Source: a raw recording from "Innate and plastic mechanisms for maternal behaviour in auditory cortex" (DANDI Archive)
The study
Mouse pups away from the nest emit ultrasonic distress calls, and virgin females can learn to retrieve them while co-housed with a mother and litter. The authors imaged calcium in excitatory or inhibitory neurons of female auditory cortex during pure tones, recorded pup calls and calls morphed faster or slower, to ask how much call sensitivity is innate and how experience and oxytocin shape it.

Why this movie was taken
It is one of many recordings, made at baseline, at first retrieval and 24 h later. Here mouse NV41 (C57BL/6), a pup-naive virgin, is at baseline before co-housing. In vivo two-photon imaging shows a calcium indicator (type not recorded) in inhibitory neurons; a cell brightens as calcium rises with firing. Prototypical calls (most common interval between syllables; the session name lists 71b, j6a and 61f) were played, but sound times are not stored. One grey panel, 228 frames, about 0.26 s apart, 0 to 58.11 s, excerpted from raw frames 786-1019 of 1220. Running mean of 7 frames (1.8 s) blurs fast changes; 1.3 px smoothing; fixed contrast; no motion or bleaching correction. Fine flicker is photon noise. Scale and depth are not recorded.

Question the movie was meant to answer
Do inhibitory neurons in a pup-naive female's auditory cortex change their calcium signal while prototypical pup calls are played, and if so, which cells and how?

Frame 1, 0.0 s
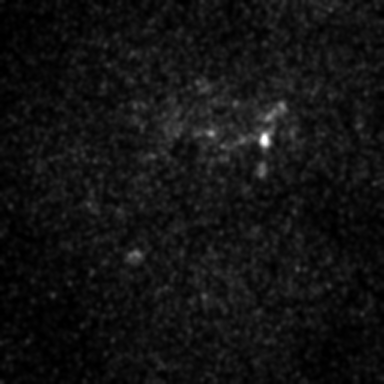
Inhibitory interneurons make up a minority of cortical neurons, roughly 10 to 20 percent in mouse, and here only they carry the calcium indicator; the excitatory cells they control are present but dark. In other auditory cortex work, sound reaches interneurons through thalamic and local excitatory synapses. Their spikes open voltage-gated calcium channels, and the GABA they release restrains pyramidal cells, shaping which sounds drive output and when. The experiment asks whether prototypical pup calls already engage these cells in a female with no pup experience, before co-housing and any oxytocin-dependent plasticity.

At this moment the visible population is mostly quiet, or its resting calcium is too low to see. The strongest signal comes from one compact structure, with beaded, neurite-like segments running from its vicinity in two directions and a dimmer oval body close by. These may be a soma and its dendrites, or a thick branch crossing the focal plane. A separate, rounder and dimmer profile farther off is probably another soma. A single frame cannot tell firing from high resting calcium or strong indicator expression, so the brightest structure is not yet evidence of a call response. Changes from this starting level will be the test.

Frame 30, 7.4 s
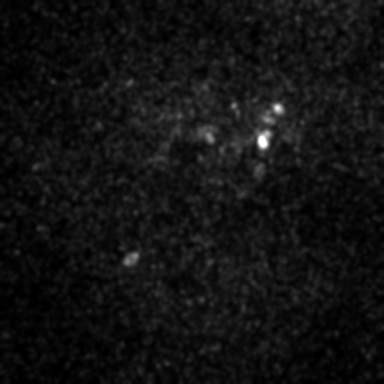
The labelled interneurons show no clear shared calcium transient over these seven seconds. The brightest structure never goes dark, which fits high resting calcium, sustained firing or heavy indicator expression better than a brief burst that decays. Its core sits at the display ceiling, however, so only its margin can report change, and that margin dims between about 2.5 and 4.5 s and then recovers. The lone rounder profile brightens only slightly, and now shows a faintly darker centre. That look is expected if the indicator fills the cytoplasm but not the nucleus, so it strengthens the case for a soma.

The small bead at the far end of the short neurite-like chain is the best candidate for a local change: it brightened by about 2 s, dimmed, and is now bright again, while the branch running the other way has faded. Separate calcium signals in thin processes could do this. However, its first dimming coincides with that of the brightest structure, and well-separated cells have shifted in the same direction from about 5 s, so the brain has moved. An accompanying focus change could bring one process into the plane and lose another. Without sound times, neither change can be assigned to a pup call.

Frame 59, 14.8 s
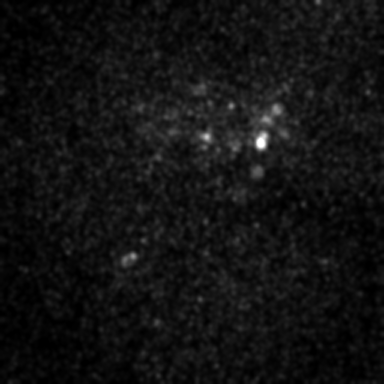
The far bead of the short chain loses signal while the other labelled interneurons show no clear call-like transient. It stays bright until about 11 s, roughly four seconds in all, then drops by about 40 percent over the next two to three seconds, to near the level of the middle bead by 13.8 s. Calcium being cleared as firing tapers off could do this, since pumps and exchangers return calcium to rest. A single burst usually decays within one to a few seconds in indicators of the GCaMP family, so the fall alone would fit, but the plateau before it would need repeated firing.

A focus change is at least as likely. The lone putative soma gives up its own slight gain at the same time, losing roughly a quarter of its modest signal around 11 to 12 s. The tissue has again shifted slightly as a whole, and the profile on the other side of the brightest structure has changed from a diffuse patch to a compact spot, as if a different slice of it were in the plane. The brightest structure stays bright, but its saturated core cannot reveal changes in activity.

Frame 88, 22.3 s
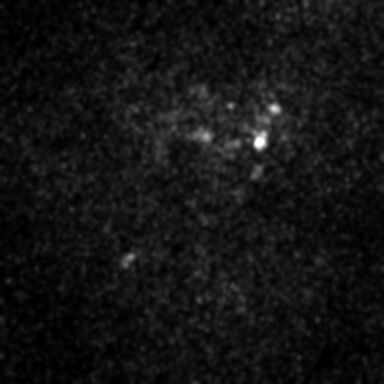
The far bead of the short chain regains signal, returning to about its earlier peak level and making this the clearest change among these interneurons now. It fades further until about 18.4 s, then climbs to a clear peak by 21.0 to 21.5 s and is still bright at 22.3 s. This recovery rules out bleaching and makes one-way focus drift an incomplete explanation for its earlier fade. A rise over two to three seconds after a slower fall fits renewed calcium entry, by spikes or local synaptic input, followed by gradual clearance. The middle bead recovers only briefly around 19.2 to 20 s and is dim again as the far bead peaks, so the two may be separate cells or processes.

Focus wobble remains a rival: the oval body and the lone putative soma both look narrower. The unsaturated margin of the brightest structure and the putative soma both gain slightly around 20 to 21.5 s, alongside the far bead. Such loosely shared timing could be common drive, but a small movement of the plane would also produce it. A call response is possible but untimed.

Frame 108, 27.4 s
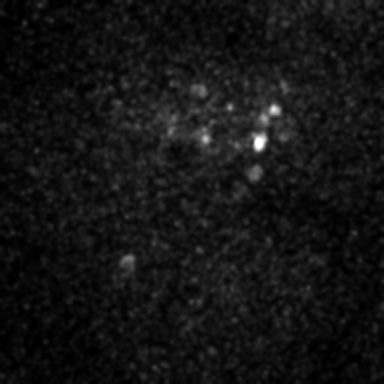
The imaged plane probably moved through these interneurons, but the haze of unresolved processes between them also brightens. Around 23.3 s this diffuse signal rises by roughly 15 to 20 percent across much of the field, including areas without a visible cell, subsides by about 25.5 s, and rises again by about 27 s. In striatal cholinergic interneurons such neuropil signal sums the activity of many dendrites and axons (PMC6338468), so shared input or arousal could drive it here; tissue movement could contribute too.

By 27.4 s the oval body beside the brightest structure has become rounder, broader and somewhat brighter, while the distant putative soma has widened from a narrow streak to a cap with a dim tail. Firing would raise the signal of a cell without changing its outline, so shape changes in two well-separated profiles fit a focus shift. The rounder outline makes the oval body a likelier soma.

The far bead of the short chain dims by about 24 s, recovers by 25.6 s and stays bright. It also looks smeared at 23.0 s, as brain motion would cause. The middle bead now brightens alongside it, weakening my earlier suggestion that the two are separate. No call-evoked response can be identified here.

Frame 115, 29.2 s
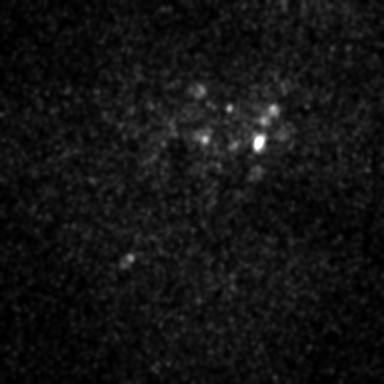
A rounded profile on the far side of the cluster emerges as a second interneuron soma, with a brighter rim around a darker centre, probably because the indicator is kept out of its nucleus. It strengthens from a faint patch to its brightest at about 28.2 to 28.7 s, then starts to dim. Calcium entering during firing could do this within two seconds, but a plane moving into the cell's middle would also reveal its nucleus.

The focal plane does appear to be shifting through the labelled interneurons, so the dimming elsewhere need not mean that firing has fallen. The distant putative soma shrinks from a cap with a tail back to a narrow oblique streak, and the oval body beside the brightest structure fades gradually. Both had enlarged together by 27.4 s, and this joint reversal supports focus wobble over separate calcium events in two distant cells.

The far bead of the short chain stays bright until about 28.2 s, then dims while its middle neighbour holds its level. Calcium clearance could do this, but the timing overlaps the focus change. A small isolated spot nearby brightens slightly, as expected if some processes enter the plane as others leave. No interneuron shows a call response that can be separated from motion.

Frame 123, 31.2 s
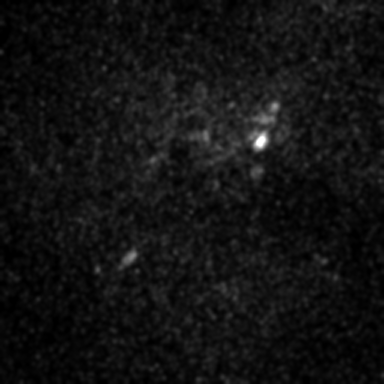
The labelled interneurons again appear to move relative to the imaging plane, so most of this dimming probably does not report falling activity. The far-side soma with the dark nucleus loses its ring and fades smoothly from 29.2 s to near its earlier faint level by 31 s, as clearing calcium would look, but the small isolated spot near it fades too, and the compact profile across from the brightest structure loses its bright part mostly between 30 and 31.2 s. Around 30.5 to 31.0 s the middle bead smears into a sideways band, the brightest structure gains a faint shoulder, and the distant putative soma lengthens into a fuller streak. The whole tissue also starts to jump back toward its earlier position. Such changes in well-separated cells point to motion, and the running mean would blend displaced positions.

Interneurons can inhibit one another, so opposite calcium changes are possible in principle, but they would not reshape cells. The small oval body below the brightest structure holds its level. No call response can be separated here, and the mixed losses and gains suggest more complex movement than the simple return I inferred at 29.2 s.

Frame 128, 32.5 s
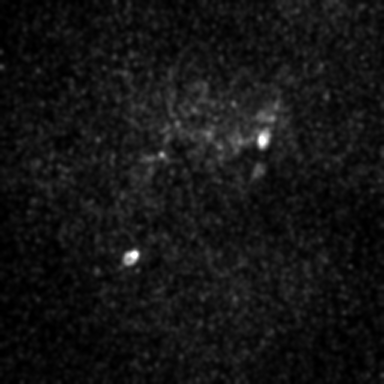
The distant putative soma brightens strongly and steadily from 31.2 to 32.5 s, becoming a compact oval with a bright rim, a darker centre and one especially bright end. That rim is expected when indicator fills the cytoplasm but not the nucleus, so this is now quite convincingly an interneuron cell body.

Firing that opens voltage-gated calcium channels is now the likelier main cause. The cell showed a similar section, with rim and darker centre, at 7.4 s, when the tissue lay in nearly the same position, yet its signal is now already about twice as high. Motion still adds to the change: the whole tissue has jumped, the cell went from a streak to a rounded section, the far bead of the short chain fades, the small oval body gains a tapered tail, a faint branch appears beside the brightest structure, and a thin process with a bright spot emerges between the two cell groups. Because the running mean turns a sudden step into a ramp this long, the gradual rise so far does not reveal the true speed. A call response remains unproven.

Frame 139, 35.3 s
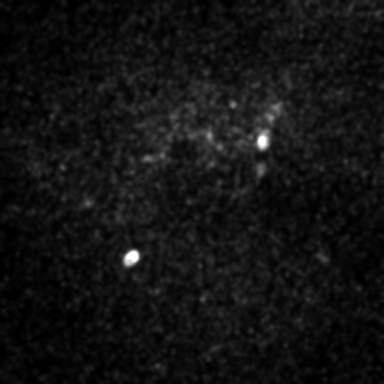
The distant interneuron soma is now the best candidate for a real calcium rise. It brightens further from 32.5 to about 34.5 s, reaching at least four times its usual signal, and is only slightly past its peak at 35.3 s, while its oval outline and position change little. Rising calcium would do this by brightening the cytoplasm in place. The climb lasts about three seconds, longer than the averaging would stretch a single step, so repeated firing fits better than one brief burst. Its darker centre has almost filled in, but this need not mean calcium entered the nucleus: the cell reaches the display ceiling, and the plane may have left the nucleus.

The diffuse haze of fine processes brightens at the same time, peaking around 33 to 34 s, most strongly among the processes near the upper cluster. Many interneuron processes may therefore be active together, perhaps through shared input or arousal, although the jump of the tissue just before could alter the haze as well. A faint soma-sized ring beside the brightest structure is clearest at 33.0 to 33.8 s, then fades; the faint branch I noted at 32.5 s was probably part of its rim. The small oval body loses its tail and narrows, and the thin process loses its bright spot, so the plane is still settling. A call response remains untimed.

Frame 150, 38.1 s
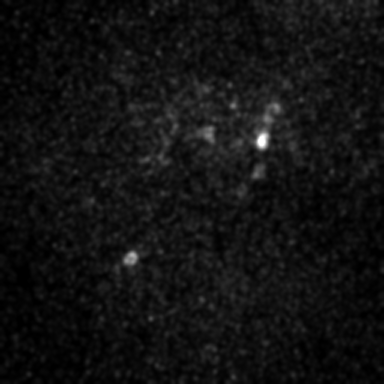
The distant interneuron soma now dims in place, as expected if firing has slowed and pumps and exchangers are clearing its calcium. Its signal falls progressively from 35.3 to 38.1 s while its position holds and its outline shrinks only a little, becoming rounder. A dark centre reopens by about 36.4 s, leaving a complete dim rim by 38.1 s. The nucleus is therefore in the plane, and the earlier filled look was probably mostly display saturation. With the preceding rise and hold, this makes a calcium event lasting several seconds more plausible, probably from repeated spikes.

Focus drift is not excluded. The small oval body broadens and regains a tail, a patch between the cell groups condenses into a compact profile, faint branching processes appear, and the far bead becomes a small hook. These look like new sections through cells and neurites. Even if the soma's event is real, it could be spontaneous rather than call-evoked.

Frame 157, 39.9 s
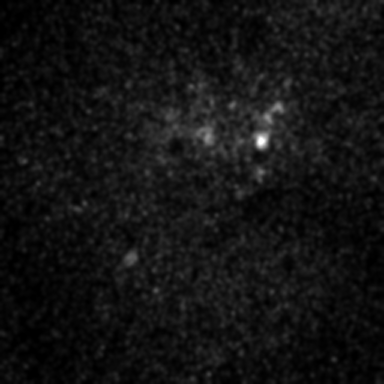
The distant interneuron soma completes its fall, and by about 39.5 s it is back at the signal it held before its rise. A return to that level is what calcium clearance predicts, so this tail probably continues the same recovery. It is somewhat steeper than the earlier part, though, and the dark centre closes by about 38.9 to 39.4 s, leaving a faint, evenly filled oblique oval. Falling calcium should dim the cytoplasm but leave the nucleus dark, so the plane has probably also slid from the nucleus toward the cell's edge, although noise could hide a weak rim. The earlier fall, with the nucleus in view, remains the better evidence for a calcium event.

Other cells support some plane change. The branching processes break up and fade by 39.4 s, the hooked far bead straightens into an angled segment, and the small oval body narrows. A round dark patch stands out in the haze where the branches were; it has been there throughout, so it is an anatomical gap in the labelled neuropil, perhaps a vessel in cross-section or an unlabelled soma. No resolved interneuron shows a new calcium rise separable from this motion.

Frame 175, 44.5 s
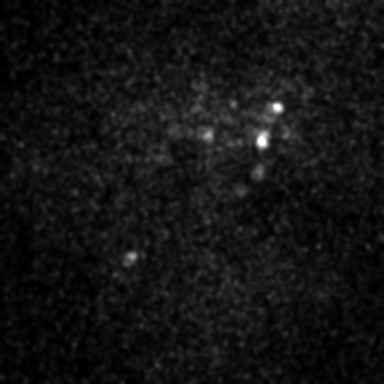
The far bead of the short chain gives the strongest new signal among these interneurons. It makes a small rise around 41.2 s, dims again by 43.0 s, then brightens about threefold by 44.5 s into a compact round spot that rivals the brightest structure. Calcium entering during renewed firing or local synaptic input could do this, and the 1.8 s averaging means the true rise could be much faster. The middle bead fades as the far bead peaks, as it did at 21.0 s, which revives the possibility that they are separate cells or processes.

The bead also changes from an angled segment to a round spot, so a new section through the same neurite could contribute. The plane is still moving: a thin, broken process appears beside the brightest structure around 42.2 to 43.0 s and then fades, while the small oval body refills. The diffuse haze rises modestly around 40.7 s and again by 44.5 s, the second time with the bead, so some wider input or movement may be shared. The distant soma regains only a little signal, mostly at one end. It lies where it did at its peak near 34 s, yet stays near its usual dim level, which strengthens the case that its earlier brightening was calcium. Recurring rises in the far bead make it worth testing against call times, but spontaneous activity remains possible.

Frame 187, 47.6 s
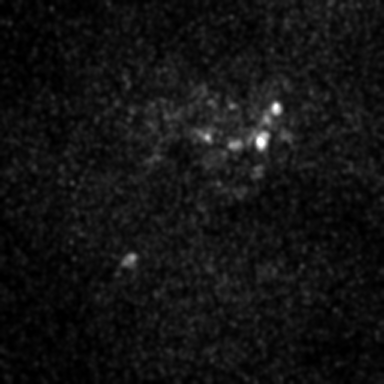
The far bead of the short chain holds its signal for about three seconds, longer than the averaging alone would stretch a brief event, so lasting calcium entry, slow clearance or a stable new section through the neurite all fit. It narrows only late, from 46.6 s. The middle bead brightens from about 46.1 s while the far bead is still bright, and the chain now runs almost unbroken to the brightest structure. That favours one beaded neurite, weakening my suggestion at 44.5 s that the beads are separate, though neighbouring processes could line up this way.

A profile on the other side of the brightest structure grows from a faint streak into a compact spot between 45.1 and 47.1 s. Local calcium entry could do this, but the small oval body meanwhile fades and breaks up, and a faint soma-sized disc appears nearby at 47.6 s. These opposite changes fit a tilting or sliding plane better than shared activation. The distant soma fills out only slightly, so no population-wide call response is evident.

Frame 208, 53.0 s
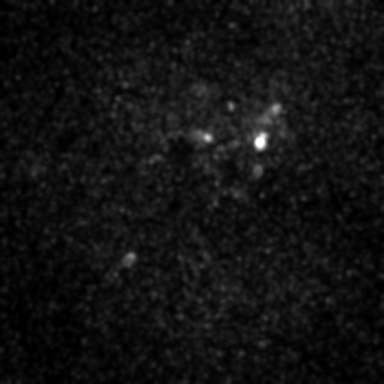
The far bead of the short chain brightens a second time and then loses its long-held signal, probably owing at least as much to a new imaging plane as to calcium clearance. It sags slightly to about 48.6 s, climbs back to its earlier peak by 50.7 s, stays bright to about 51.7 s, then falls steeply by 53.0 s. A single brief burst is a poor fit; two bouts of firing with slow clearance between them, or a shifting section through the neurite, fit better. The averaging could have stretched an abrupt loss into this final fall.

The middle bead also peaks around 51.5 s, and it and the compact profile on the other side of the brightest structure collapse with the far bead. Shared drive followed by clearance is possible, and would suit processes of one cell, but three neighbouring structures lost together also fit a step of the plane. The next profile along changes from a diffuse patch to a bright spot with a tapering tail, probably a different section through a neurite. The small oval body refills by about 49.4 s, then shrinks, and the faint soma-sized disc is lost by about 48.6 s. The distant soma dims only slightly, so no call response separable from motion is evident.

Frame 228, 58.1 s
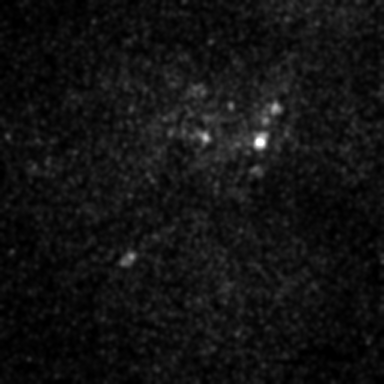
The interneurons end the recording without a shared calcium rise, and their last changes fit movement through the imaging plane better than a call response. The far bead of the short chain and the spot with a tapering tail across the brightest structure both blur and dim to about 54.8 s, then partly recover by 55.6 to 56.3 s. Common synaptic drive could link them, but it would not smear both profiles or turn the far bead from a diffuse patch back into a round spot. The middle bead sharpens by 57.3 s, keeping one beaded neurite plausible. The distant soma shifts between streak and fuller oval without a sustained gain.

Across the minute, that soma's rise and fall from about 31 to 39 s remains the best candidate for real activity, because no other movement of the plane made it nearly as bright. The far bead's repeated rises, the brief brightening of the far-side soma near 28.5 s and the recurring swells of diffuse haze are weaker candidates. None can be called pup-call-evoked without sound times and motion correction, and absent responses here do not show that these cells are insensitive.

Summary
Cortical interneurons receive thalamic and local excitation; their spikes admit calcium, and the GABA they release restrains neighbouring cells. Here only interneurons carry the indicator, and few are visible above background. The core of the brightest structure stays at the display ceiling, so its activity can hardly be read. The far bead of the short beaded chain brightens by 7.4 s, stays bright to about 11 s, fades to about 18.4 s and peaks again at 21.0 s. Around 27 s, distant cells change outline together, showing that the imaging plane moves, and a far-side soma with a dark nucleus brightens briefly near 28.5 s. The distant soma brightens from 31.2 s, peaks near 34.5 s at more than four times its usual signal, and returns to that level by about 39.5 s. A dark nucleus is visible during part of this rise and early fall, making this the best candidate for calcium entry and clearance. The far bead brightens again by 44.5 s, peaks a second time at 50.7 s and fades by 53.0 s, probably with a focus contribution. The resolved somata never brighten together, but the diffuse haze between them swells modestly near 23, 27, 33, 41 and 45 s. The recording ends with motion-like changes.

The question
The movie answers this partly: it shows signal changes in some inhibitory neurons or processes, but not that calls caused them. The distant soma is the strongest candidate, dim at 27.4 s, bright with a darker centre at 32.5 s and dim again at 44.5 s. The far bead is weaker evidence: faint at 0.0 and 32.5 s, bright at 27.4 and 44.5 s, but changing shape as it does so. The two do not rise together. The haze may report many processes active at once, but its first large swell leaves the distant soma dim. Without sound times, spontaneous firing and evoked responses look alike, and uncorrected motion can mimic both. The movie neither demonstrates nor excludes innate call sensitivity, and it includes no experienced female for comparison.

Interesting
1. The distant soma stays above half its peak rise for more than four seconds, well beyond the averaging. This could mean repeated spiking, perhaps spontaneous or linked to arousal; in mouse auditory cortex, arousal can raise or lower the activity of individual somatostatin interneurons (PMC10216262). I am fairly confident of a calcium component, because the tissue returns to almost the same lateral position at 41 to 43.5 s and the cell is then near its usual dim level, though its depth may differ. Motion-corrected raw frames, a calcium-independent structural marker, silent trials, and pupil and movement tracking would test this.

2. The far bead brightens while the distant soma does not, and the reverse also occurs. This could be local dendritic calcium or separate activity in different cells. My confidence is low: the bead's brightness hardly follows the sideways shift of the tissue, so lateral drift does not explain it, but its shape changes suggest depth changes, and axial shifts of a few microns are known to alter the signal of small structures (PMC7318612). A z-stack would trace the beads' connections, and fast volumetric imaging would separate motion from calcium.

3. The haze swells by roughly 10 to 35 percent in several regions at once, and at 33 s it accompanies the distant soma's rise. In striatal cholinergic interneurons, such neuropil signal reflects the collective activity of many cells (PMC6338468), so it may be a population signal here. My confidence is moderate that the swells are real and low about their cause, since one coincides with a jump of the tissue. Aligning them to call times and to movement would decide.

4. One structure stays bright throughout, perhaps through tonic firing, high resting calcium, heavy indicator expression or damage. I am confident it persists, not why. Unsaturated imaging, targeted recording and later labelling of interneuron subtype could distinguish these.

